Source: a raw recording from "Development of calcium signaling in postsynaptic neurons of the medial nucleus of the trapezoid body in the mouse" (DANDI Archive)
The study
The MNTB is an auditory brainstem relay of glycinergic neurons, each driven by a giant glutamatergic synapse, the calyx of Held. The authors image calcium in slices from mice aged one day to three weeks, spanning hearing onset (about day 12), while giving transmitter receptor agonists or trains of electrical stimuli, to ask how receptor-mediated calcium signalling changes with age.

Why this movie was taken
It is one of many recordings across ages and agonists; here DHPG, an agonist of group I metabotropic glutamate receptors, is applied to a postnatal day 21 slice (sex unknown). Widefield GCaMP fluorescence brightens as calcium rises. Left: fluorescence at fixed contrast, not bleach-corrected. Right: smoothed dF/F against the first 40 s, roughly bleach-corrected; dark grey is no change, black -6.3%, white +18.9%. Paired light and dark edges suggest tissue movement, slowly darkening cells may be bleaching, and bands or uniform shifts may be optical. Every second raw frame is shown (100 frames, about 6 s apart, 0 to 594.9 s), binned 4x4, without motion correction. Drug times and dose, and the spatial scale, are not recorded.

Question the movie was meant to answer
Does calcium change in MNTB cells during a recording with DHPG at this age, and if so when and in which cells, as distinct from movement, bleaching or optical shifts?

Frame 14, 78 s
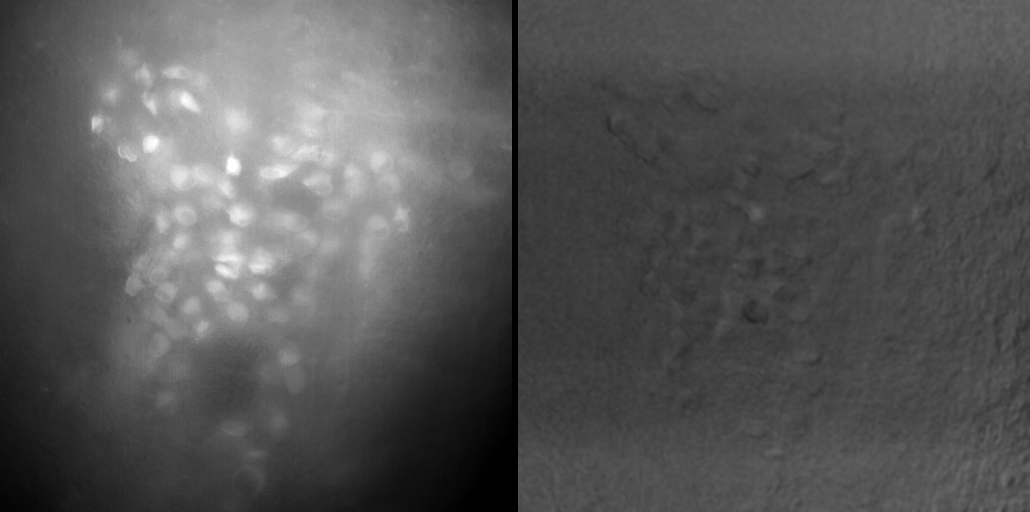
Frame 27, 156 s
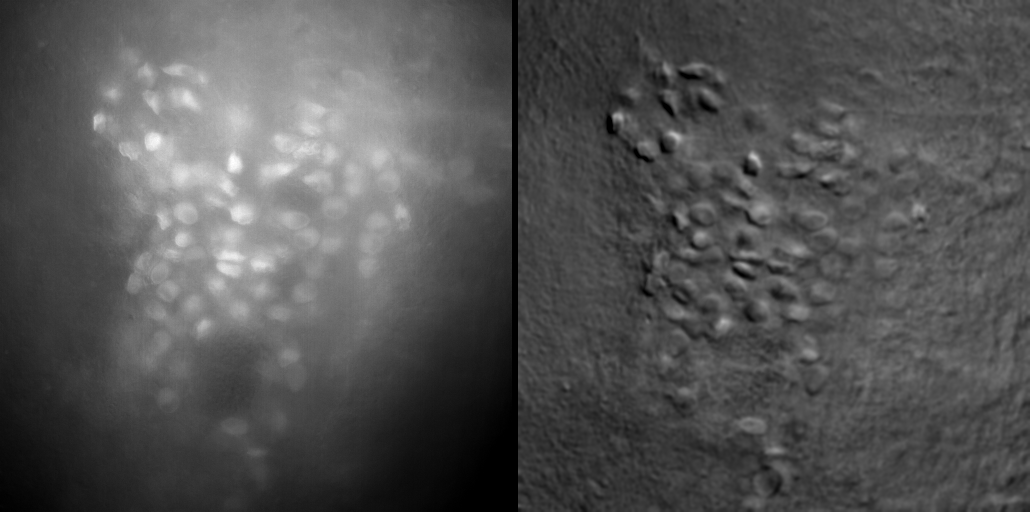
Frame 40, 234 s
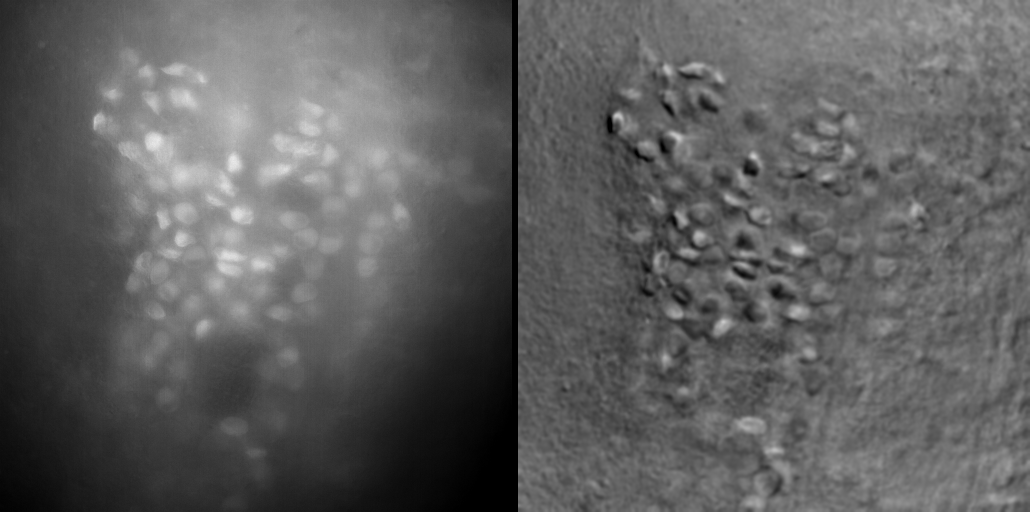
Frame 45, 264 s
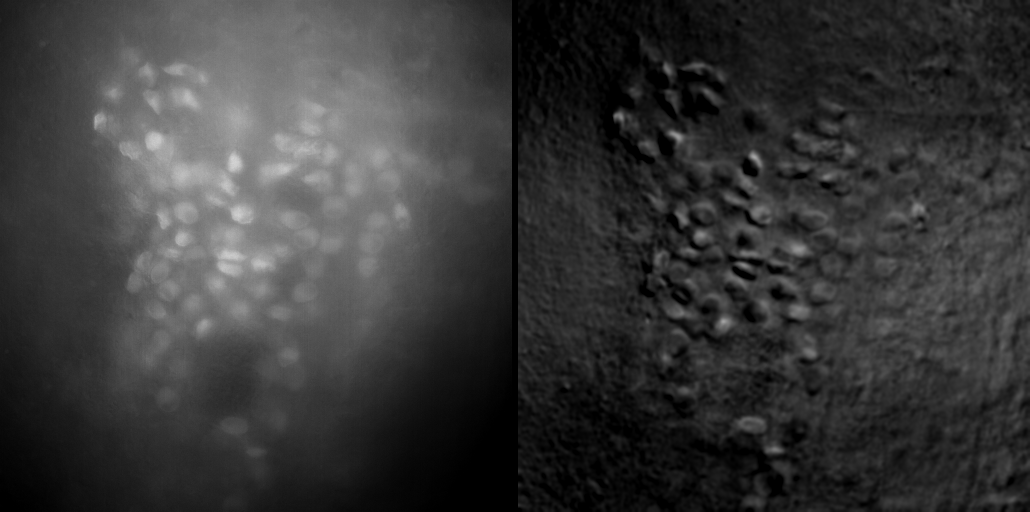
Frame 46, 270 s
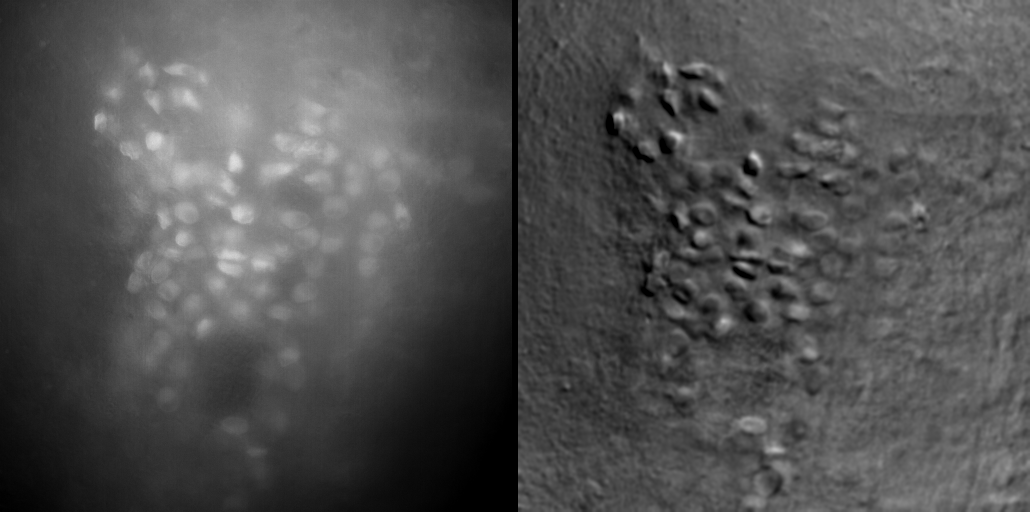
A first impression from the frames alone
One neuron's calcium steps up, climbs again and decays over minutes while neighbours stay flat. The soma fills in dF/F at 78 s and stands out clearly at 96-114 s, when nearby somata show only thin paired edges. The notes measure a step at 72 s, a peak near +5% at 114 s and a fall to about half by 222-234 s. Most of the rise precedes the focal change from about 126 s. Two-stage onset and slow decay would fit IP3-driven store release followed by calcium entry. A rise in only one clear cell suggests patchy group I mGluR coupling at P21, or an unusually excitable or stressed cell. That DHPG caused it is a guess.

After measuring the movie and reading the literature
Slow calcium rises in a few mature neurons
In a brain slice from a three-week-old mouse, a hearing-related nerve cell brightened abruptly at 72 s, another cell had done so at 30 s, and a broader glow joined the first cell from 90 s; whether the drug or spontaneous activity caused this cannot be told.

The tests that would settle the cause cannot be run: there is no vehicle or blocker recording at this age and no logged drug time. Defocus was not simulated.

What is seen is this. MNTB neurons at three weeks barely respond to DHPG in the source paper (1.7% on average). Yet one soma brightens abruptly at 72 s. After registration and subtraction of a local ring it jumps from 0.3% to 3.4% between shown frames, dips to 2.1% at 84 s and reaches 4.7% by 114 s, with baseline noise of 0.15%. Nearby discs stay flat, and none of 105 other sites matches it in one uniform comparison.

The first account needs two changes. Neighbours were not all flat: another soma about 77 px away stepped up at 30 s and faded by about 84 s, partly hidden by the display baseline. That makes 2 clear early steps among about 106 sites. And the two-stage waveform may mix two sources. The early signal is compact; from 90 s a broader signal appears, about 4 px higher, spilling past the soma outline. A two-component factorisation gives one source that fades as another rises, and simulated movement gives the wrong signs. I favour a second, out-of-focus neuron, at 55% only. Against it, the second component is no larger than movement or noise in control discs, source 1 rises again later, the soma core also climbs, and stage 2 coincides with sideways drift. Widefield imaging sums depth and could produce exactly such a merged waveform. The reported decay depends on the background chosen.

A second P21 DHPG recording has similar events: two touching bodies from 42 s and a third place from 102 s. A third has none. A P21 AMPA recording with the same subject id has no detections in its first 240 s, and two P7-labelled DHPG movies have no early ones. So early events occur in 2 of 6 movies, both P21 DHPG.

Did DHPG cause it? In the P7 DHPG movie the field brightens from about 132 s to 330 s, matching the paper's 3-min bath if it began near 2 min. On that schedule these events came first. But the schedule may differ, and the counts lean towards DHPG sessions. I put 60% on a cause other than DHPG. Store release and calcium entry are untested.

The nearest paper opened describes spontaneous slow calcium events of similar length in striatum. What is left as new is only their likeness in P21 MNTB slices, in two movies. Unhealthy cells and illumination remain possible causes. The practical value is a caution about baselines and a reason for a vehicle control.

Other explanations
1. One neuron, two stages (30%), for example store release then calcium entry. For: stage 2 starts within 18 s at the same place, the lower soma core rises in both stages, the second singular value is not above the control range. Against: centroid shift, spread beyond the soma outline, source 1 fading as source 2 rises. Mechanism untested.
2. DHPG response in a few cells (40%; compatible with either source count). For: the counts above, and the paper's small P21 mean response of 1.7%. Against: onset probably before drug arrival, spread over 30-102 s.
3. Movement or focus. Under 5% for the first rise; about 15% for the stage-2 shape. Simulated residual shifts of 0.5-1 px give opposite signs at upper right (+40 to +81) and lower left (-92 to -177); the data are positive at both (+200, +38), and no other site comes close. Defocus was NOT simulated and stays open.
4. Damaged superficial cells or light-evoked activity: not tested, not excluded.
5. Presynaptic or non-calyceal glutamate bursts: not tested.

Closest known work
PMC3893197 (opened by keyword), nearest: spontaneous slow calcium transients up to about 200 s in striatal putative neurons and astrocytes, store- and mGluR5-dependent; about 5% of neuronal events exceed a minute. Same: slow, scattered over cells, no agonist needed. Differs: striatum, Fura-2, pharmacology done, about 13 active putative neurons per field. Left as new: only that similar-looking events occur in P21 MNTB slices, in 2 movies, cause unknown.
PMC13679670 (opened in parts): the source paper; same preparation, population averages, no such events in the passages read.
PMC7480245 (Peng 2020, DHPG and spontaneous release): tried, not in the open collection; known only from its citation.
PMC10330867 (an id I inferred for Wang 2023): tried, not in the open collection.
PMC13197447 (abstract opening only): facilitating non-calyceal inputs to MNTB neurons; a possible drive.

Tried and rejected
Movement as cause of the first rise: rejected by registration fitted outside the soma, a 106-site comparison and simulated shifts. Haze: rejected, the ring falls smoothly at 72 s. Field-wide optical steps: controls flat at 72 s. Display processing: the rise is present in the left (unsmoothed, uncorrected) panel, so neither dF/F smoothing, the 40 s baseline nor the bleaching correction made it. Showing every second frame cannot make a rise lasting many frames, but hides rise times under 6 s and fast spikes. Widefield imaging sums depth, so it could merge two cells into one apparent two-stage event; binning and video compression limit the shape evidence. Late levels (after about 126 s) not used to claim decay. The averaged cell-minus-background trace found no drug response here but also missed the obvious P7 response, so that null was not used. Gamma direction was uncertain and neither option matches dF/F exactly: raw-unit amplitudes are approximate. Not run: defocus simulation, a formal one-source against two-source test, source separation in rec_16244211. Literature searches found no report of such events in MNTB.

